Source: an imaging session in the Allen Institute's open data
# VIP cells mark the return to running, then let it fade

After standing still for several minutes, the mouse in this experiment began to run, and nearly every VIP interneuron recorded in its visual cortex lit up. Half a minute later the animal was still running, but the cells in primary visual cortex had almost returned to rest. At the end of the session it sprinted at more than 70 cm/s and the population did not stir. The strongest activity in primary visual cortex came at another moment altogether: the mouse was standing still, its pupil was small, and the screen had just gone blank.

VIP cells are often described as the cortex's signal that the animal is running. Here, that signal depended on how long the animal had rested, on what was on the screen, and on where the cells lay.

## The circuit and the experiment

VIP cells are inhibitory neurons named after the vasoactive intestinal peptide they make. Other work has shown that they mainly inhibit somatostatin interneurons, which inhibit pyramidal cells, so their activity tends to free the local circuit to respond (Pfeffer et al., 2013). Somatostatin cells inhibit them in return. Locomotion activates VIP cells (Fu et al., 2014), whereas high-contrast patterns suppress many of them (Millman et al., 2020).

This Allen Institute session followed 39 VIP cells for 75 minutes in one six-month-old male mouse. Sixteen lay in one field in primary visual cortex (V1), at a listed depth of 51 µm. The other 23 lay in two fields in the neighbouring lateromedial area (LM), listed at 140 and 219 µm. These depths are doubtful, since the supposedly deepest field looks most like the cortical surface, with fine branches and few cell bodies. Any difference between V1 and LM below could be due to area or to depth.

The head-fixed mouse was free to run. For an hour, a photograph flashed for a quarter of a second every three quarters of a second, and the mouse earned water by licking when the picture changed. About one flash in twenty-five was left out. Trained on another set, it was now in its third session with these eight pictures. Five minutes of grey screen came before and after the task, and then a 30-second film played ten times. The mouse often licked too early, and it caught 78% of changes in the first ten minutes but a third or fewer in the last half hour.

Activity here means the fluorescence of a calcium indicator, given as a percentage above each cell's typical level while the mouse stood still during the task. It is an indirect measure of firing: 200% means three times the resting brightness.

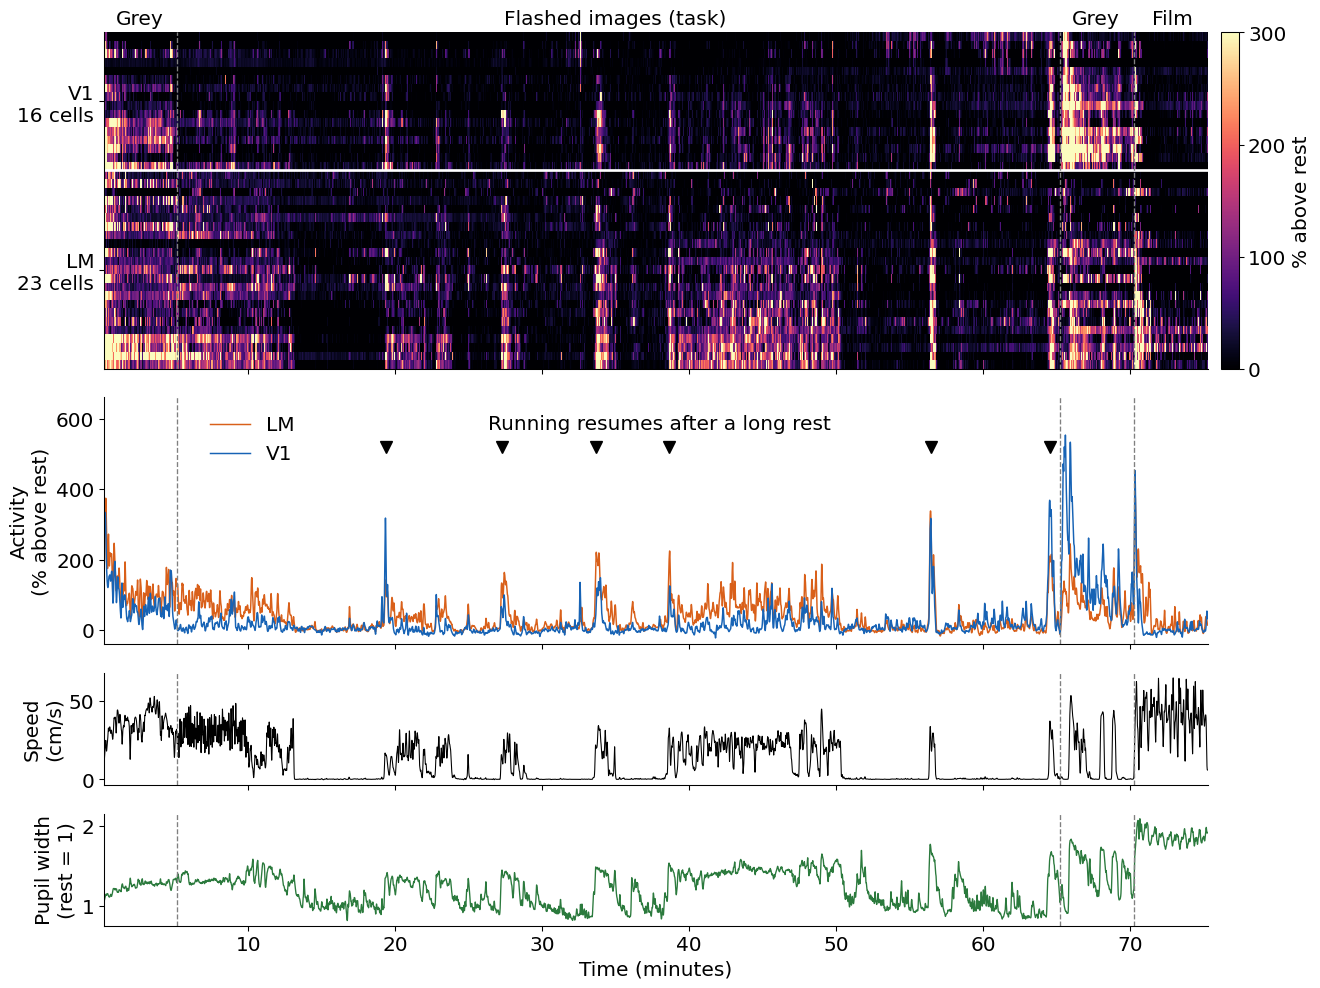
Each row at the top is one cell. The bright vertical stripes, shared by both areas, mostly fall where running resumes after a long rest. The long run between minutes 39 and 50 keeps LM moderately active and does little for V1.

## 1. Resuming a run sets off a surge that fades in about half a minute

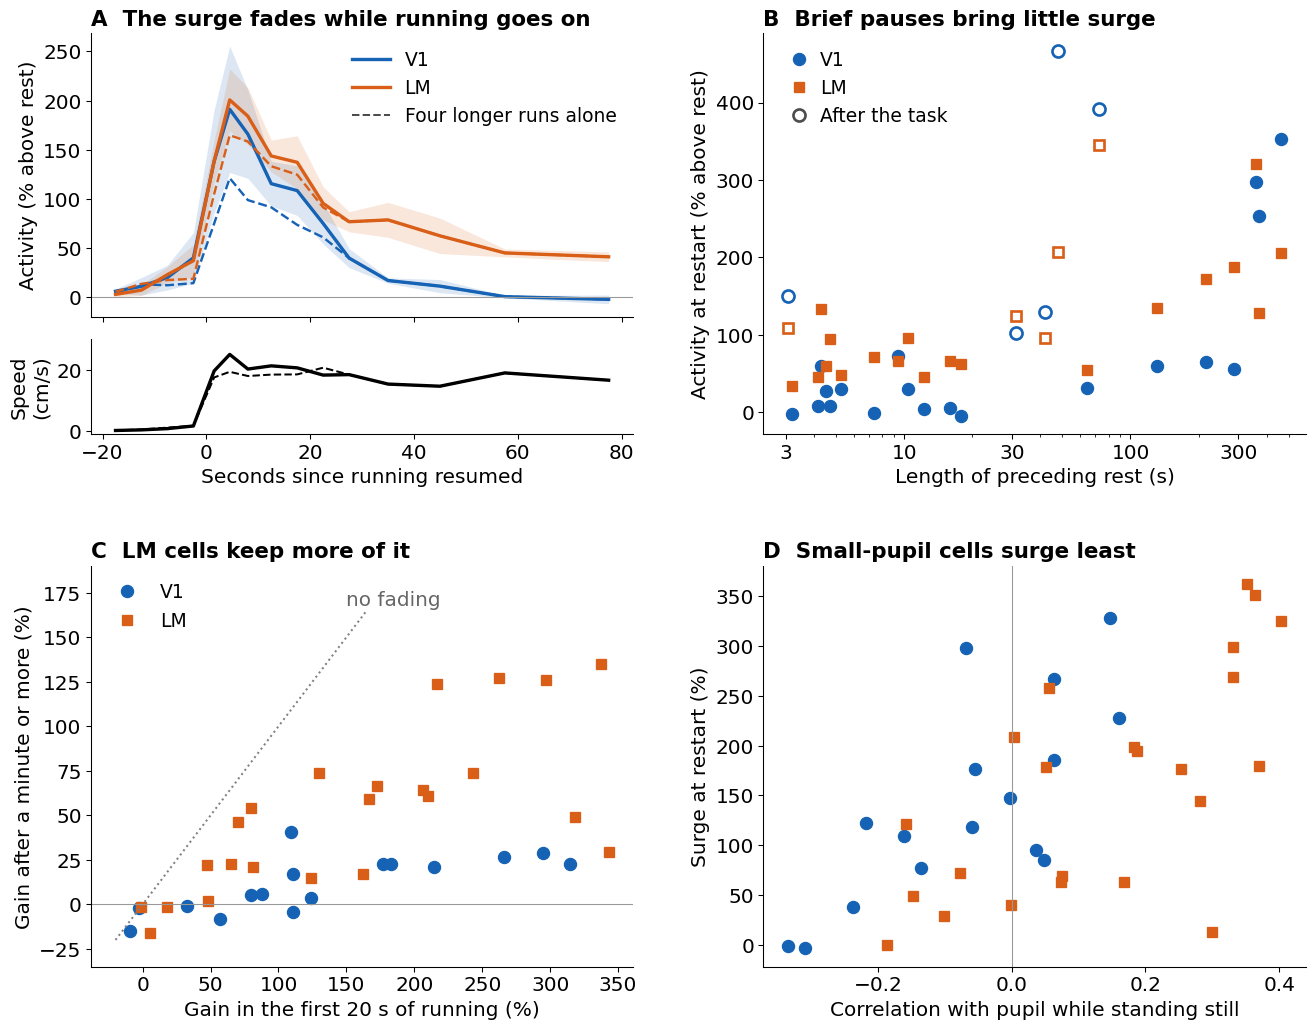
Six times during the task the mouse started running after a rest of two to eight minutes. Of the 39 cells, 35 surged more than chance timing would allow, and 31 rose on all six occasions. Average activity peaked at about 200% four to six seconds into the run. It then decayed with a time constant of roughly 15 seconds in V1 and 19 seconds in LM (panel A, which after the start counts only moments of running). The two largest surges came in runs that ended within half a minute. The four longer runs alone gave a lower peak and time constants of 19 and 24 seconds.

The mouse had not simply slowed down. In the first 20 seconds it ran at 22 cm/s, with V1 cells at 141% and LM cells at 161%. In steady running, a minute or more into a run, its speed was about the same, but V1 cells were at 16% and LM cells at 64%. Each of the four longer runs showed the decline. Together they fell from 92% to 2% in V1, and from 141% to 37% in LM, by the second minute.

The pupil was somewhat wider early in a run, but this explains only a small part of the gap. At matched speed and pupil size, V1 still fell from 123% to 20%, and LM from 148% to 71%. The fall was also present away from licking. The brain moved no more during surges than during steady running, and the tissue around the cells brightened by only about 3% as much as the cell bodies.

A surge that reaches two areas together probably comes from a shared input. Other work offers a candidate: noradrenaline axons in cortex are most active as walking begins and then decline, while acetylcholine axons stay active throughout (Reimer et al., 2016). A noradrenaline-like pulse on top of a steadier cholinergic drive would give this shape. That is a guess, since neither transmitter was measured.

## 2. During the task, the surge follows long rests but not brief pauses

Starting to run was not enough (panel B, filled symbols). Twelve brisk restarts after pauses of less than half a minute brought the population to 51% in the opening seconds, about the level of steady running. The six restarts after long rests brought it to 186%, at only slightly higher speed (24 against 21 cm/s).

V1 cells reached 57 to 65% after the three long rests under five minutes, and 253 to 352% after the three of six minutes or more. The LM surge followed rest length only loosely and tracked pupil size more closely (rank correlations 0.31 and 0.94), though six events cannot separate these influences.

Minutes of rest were not always needed. After the task (open symbols), restarts following rests of only 48 and 73 seconds brought the population to 313% and 365%, as high as any in the task. The first came while V1 was still raised by the end of the pictures, and the second coincided with the start of the film.

The recent past also helped to predict activity in held-out stretches of the task. Current running and pupil size accounted for about 15% of the second-to-second variance of the V1 population. Adding how much the mouse had run over the preceding 20 seconds or so raised this to 33%. In LM the gain was smaller, from 60% to 66%. Future running added nothing, but the recent history of the pupil did about as well as that of running.

These cells therefore seem to compare the animal's present state with its recent state, whether the relevant state is movement or arousal. The adaptation could lie in the neurons that supply the drive, in receptors that desensitise, or in the VIP cells' own excitability. The recording cannot choose among these.

## 3. LM cells keep a running signal that V1 cells mostly lose

Once the surge had passed, the two areas parted company (panel C). Steady running reliably raised 18 of the 23 LM cells but only 3 of the 16 V1 cells. The median gain was 51% in LM and 14% in V1, and individual LM cells ranged from a 16% drop to a 135% rise. A typical surging cell kept 39% of its early gain in LM and 9% in V1. The contrast held among the brightest cells alone, so poor visibility does not explain it.

LM activity was also graded with speed, rising from 48% at a walk of 5 to 15 cm/s to 83% above 35 cm/s. On its own, running predicted 48% of the variance of the LM population in held-out stretches, and 1% in V1.

V1 cells surge about as strongly as LM cells on average, so running does reach them. They may receive less of its steady drive, or the flashing pictures may hold them down so that only the opening pulse breaks through. In keeping with the second idea, fast steady running held V1 cells at 57% on the opening grey screen, against 26% at similar speeds during the task. That comparison also sets the start of the session against later times, so it is only suggestive.

## 4. During stillness, a quarter of the cells prefer a small pupil

While the mouse stood still, its pupil kept widening and narrowing, a sign of changing arousal. Sixteen cells, 14 of them in LM, became more active as it widened. Ten cells did the opposite, six in V1 and four in LM. The correlations were modest, averaging +0.23 and −0.20. The negative ones mostly survived allowance for eyelid opening, licking and brain motion. They were stronger late in the task, and in LM they were barely present early on.

A cell's behaviour during stillness predicted its behaviour during running (panel D; rank correlation 0.63). Cells that favoured a wide pupil surged by 223% and gained 64% in steady running. Those that favoured a small pupil surged by 56% and gained nothing on average in steady running. Three of the four cells that never joined the surge belonged to this second group.

The cells seem to lie along a continuum, which may reflect molecular type. Bugeon et al. (2022) found that most VIP cells in V1 prefer running, but that a reelin-expressing type, thought to sit in layer 1, does the reverse. Across interneuron types, state preference tracked the acetylcholine receptors they express. Neither the type nor the layer of the cells here is known.

## 5. Both areas ramp through a missing picture, but only LM signals a new one

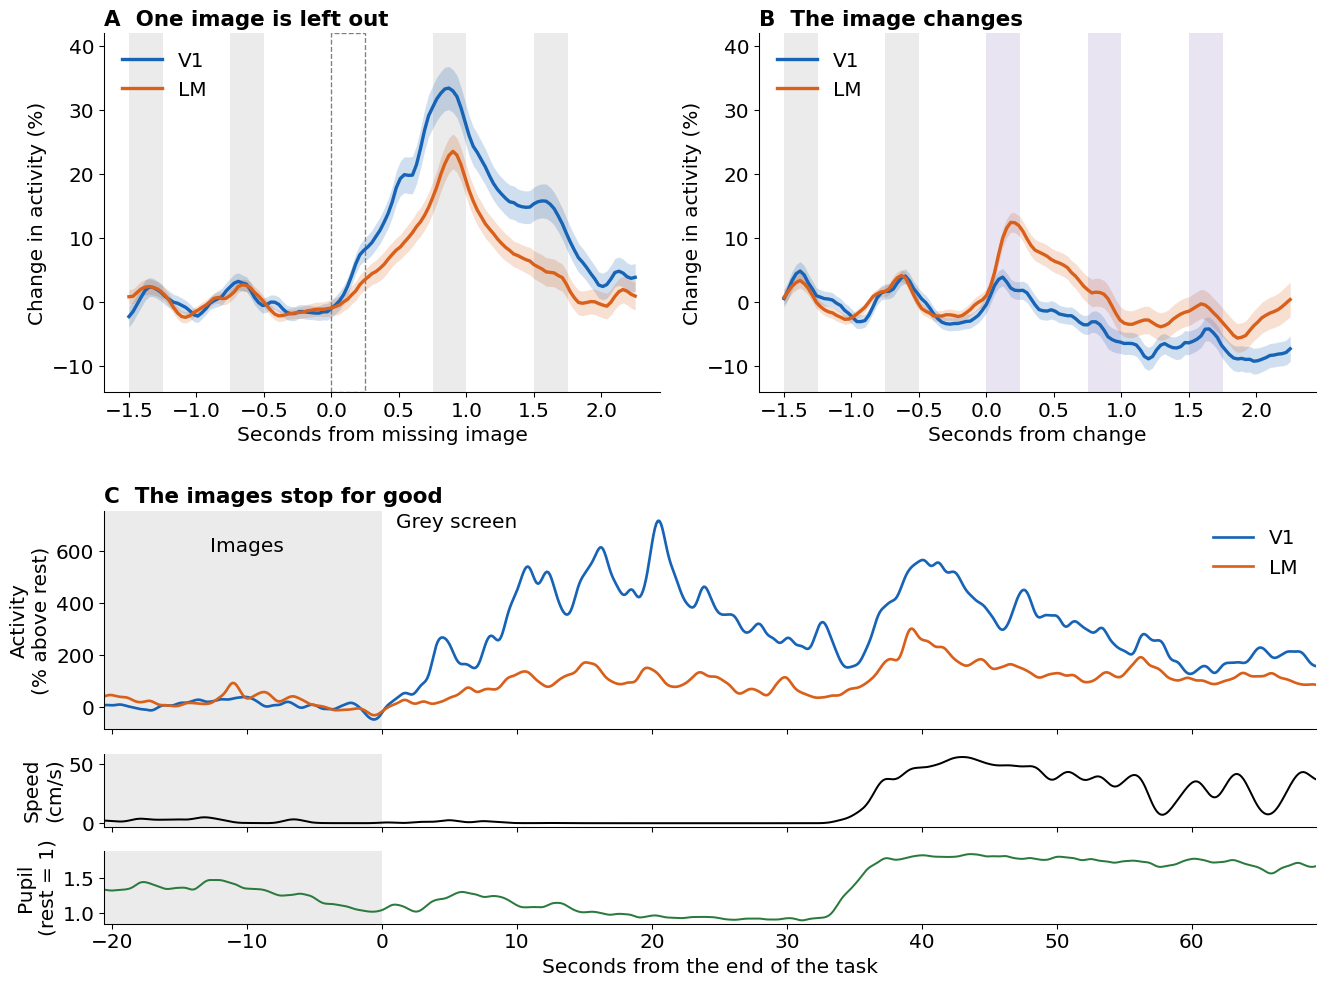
Ordinary flashes, shown as grey bars, moved the cells very little. Twenty-seven cells followed the rhythm with a ripple of about 6%, typically peaking as the picture appeared. Only two cells, both in LM, reliably distinguished among the eight pictures.

When a picture was left out, activity climbed until the next one arrived (panel A). Over 195 omissions, 12 of 16 V1 cells and 11 of 23 LM cells ramped up, while two LM cells fell. The population peaks, 0.9 seconds after the missing flash was due, were 33% in V1 and 24% in LM. Running enlarged the ramp about twofold in V1 and fourfold in LM. So even V1 cells, which show little steady response to running, are more responsive during it. The running mouse did slow after an omission, but only once the ramp was well under way.

A change of picture, shown in purple, divided the areas (panel B). Across 232 changes, 12 LM cells and no V1 cells responded more than they did to a repeat. The extra response averaged 10% in LM and under 1% in V1. It began within a tenth of a second, well before the typical lick at 0.43 seconds. Over the hour it was about the same size for caught and missed changes, although in the stationary mouse caught changes gave more (10% against 3%). Five LM cells responded to both omissions and changes.

Garrett et al. (2020) showed that novel pictures drive VIP cells, whereas familiar pictures suppress them and reveal ramps during gaps. In the third session with these pictures, the V1 cells behaved in the familiar way, while half the LM cells were driven by a change. LM may lose its response to novelty more slowly. Alternatively, its cells may always receive more excitation from neurons that respond afresh when the picture changes. One session cannot show a course of learning.

## 6. When the pictures stop, V1 cells reach their highest activity

The end of the task was, in effect, an omission that never ended (panel C). V1 activity kept climbing, unevenly, for 20 seconds and peaked above 600%. From 4 to 29 seconds after the end it averaged 403%, against 97% in LM (61% in one field, 183% in the other). Every V1 cell, and 13 of the 23 LM cells, exceeded its level in any equally long spell of stillness during the task. Even the two V1 cells that ignored the running surges took part.

The mouse gave five licks and a brief dilation at the start, then stood still while its pupil narrowed. V1 activity peaked with the pupil below its usual resting size, and running did not begin until about 35 seconds after the pictures stopped. Two to five minutes later, V1 cells in the stationary mouse still averaged 86%, against 7% during stillness in the task.

This happened once, so its size should be treated with caution. A plausible mechanism is that each picture recruits somatostatin cells, which keep VIP cells in check until the pictures cease. The omission ramp would then be the first second of a much slower release. Release alone does not explain why activity overshot and then fell on an unchanging screen, and the V1 cells with the largest ramps were not those that rose most (rank correlation 0.01). A rebound, or a response to the end of the task itself, may contribute.

## 7. A film brings the fastest running and leaves average activity near rest

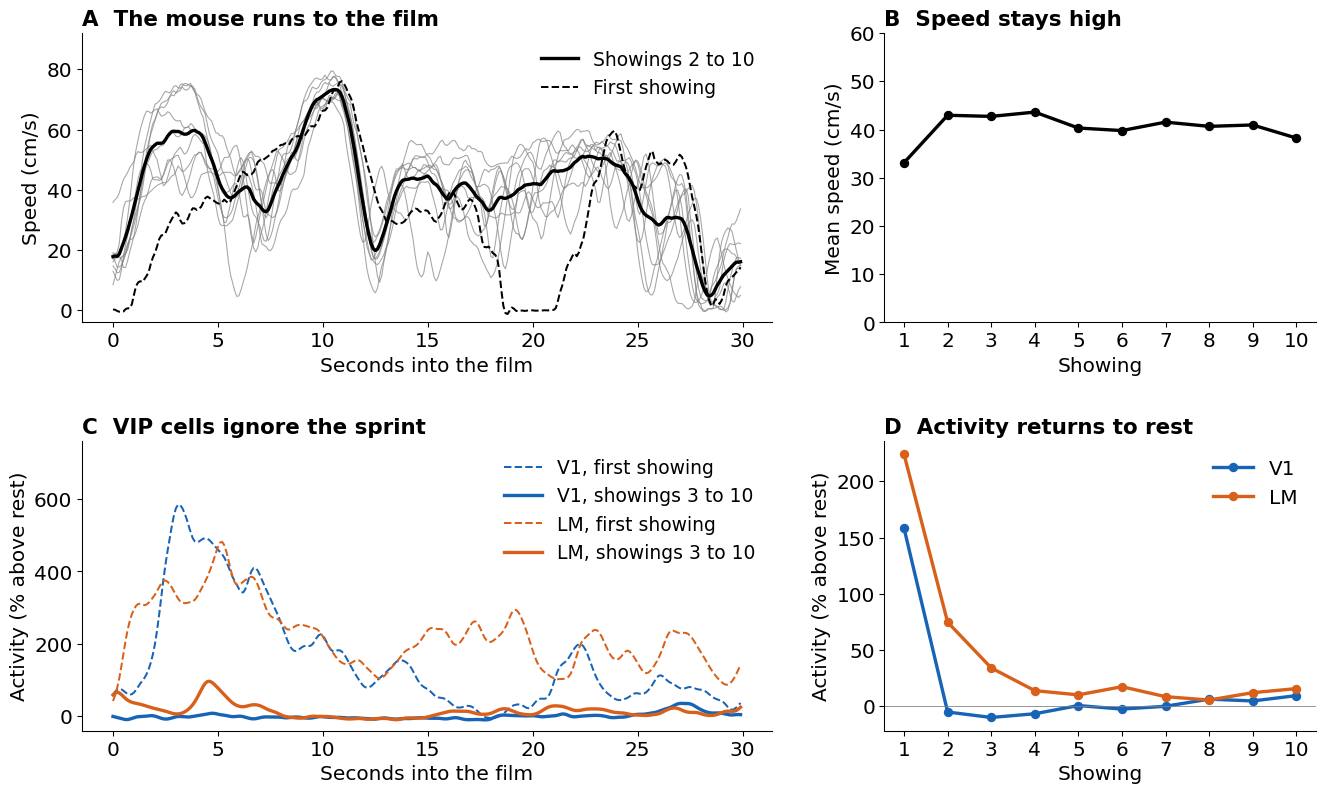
The mouse ran in step with the film, although nothing rewarded it for doing so (panel A). On all ten showings it reached 71 to 79 cm/s between 10 and 11 seconds in, and then braked hard. Its speed profile correlated at 0.63 from one showing to another.

The first showing, which also ended a rest of over a minute, produced a large surge: 158% in V1 and 224% in LM. Over showings three to ten, V1 averaged 0% and LM 15%, although the mouse was averaging 41 cm/s (panels B and D). During the sprint itself both populations sat at about their resting level (panel C). The pupil was 1.85 times its resting width, though the film's brightness may have contributed to that.

Fading of the surge is not a sufficient explanation, because comparable speeds in the task held LM at 83%. Nor had the cells fallen silent. LM lost its sustained level but kept brief bursts, one of them about five seconds into the film, and three of its cells averaged more than 50% above their late-task resting level. Fifteen LM cells and six V1 cells repeatably followed the film, or the running locked to it, most of them weakly. A continuous film, with no grey gaps, may suppress most VIP cells more completely than flashes do and override even LM's running signal. Habituation to the repeated clip could also contribute.

## 8. Cells with no response to single pictures still join the large swings

Four cells showed no reliable average response to flashes, changes or omissions. Two of them, in LM, followed the film. The remaining two, in V1, responded to none of these stimuli, yet they surged when running resumed and rose by more than 200% when the task ended. Ongoing stimulation may hold them below threshold, though one was so dim that a weak response could have been missed.

Briefer behavioural events counted for little. Across 104 rapid eye movements, neither population changed reliably. Five LM cells did, but eye movements often came with braking and licking, so the cause is unclear. Reward, which recruits VIP cells across the cortex in other tasks (Szadai et al., 2022), had little effect here. When a stationary mouse was rewarded, its pupil widened by about a tenth, V1 did not change, and LM rose by 6%, which may include its response to the new picture. When a running mouse braked to drink, activity fell by 20 to 27 percentage points.

## What this suggests about the circuit

In this mouse, three influences account for much of what VIP cells did: a shared pulse when long rest gave way to running, a steady running drive seen mainly in LM, and an apparent suppression by visual input that was strongest in V1. Speed alone was a poor guide, since a running mouse could have VIP cells at rest or at three times their resting brightness.

If these cells release pyramidal neurons from inhibition as they do in other experiments, that release would be greatest in the first seconds of renewed activity and when visual input falls away. Those are moments when extra sensitivity might be useful. Pyramidal and somatostatin cells were not recorded, so this remains a prediction.

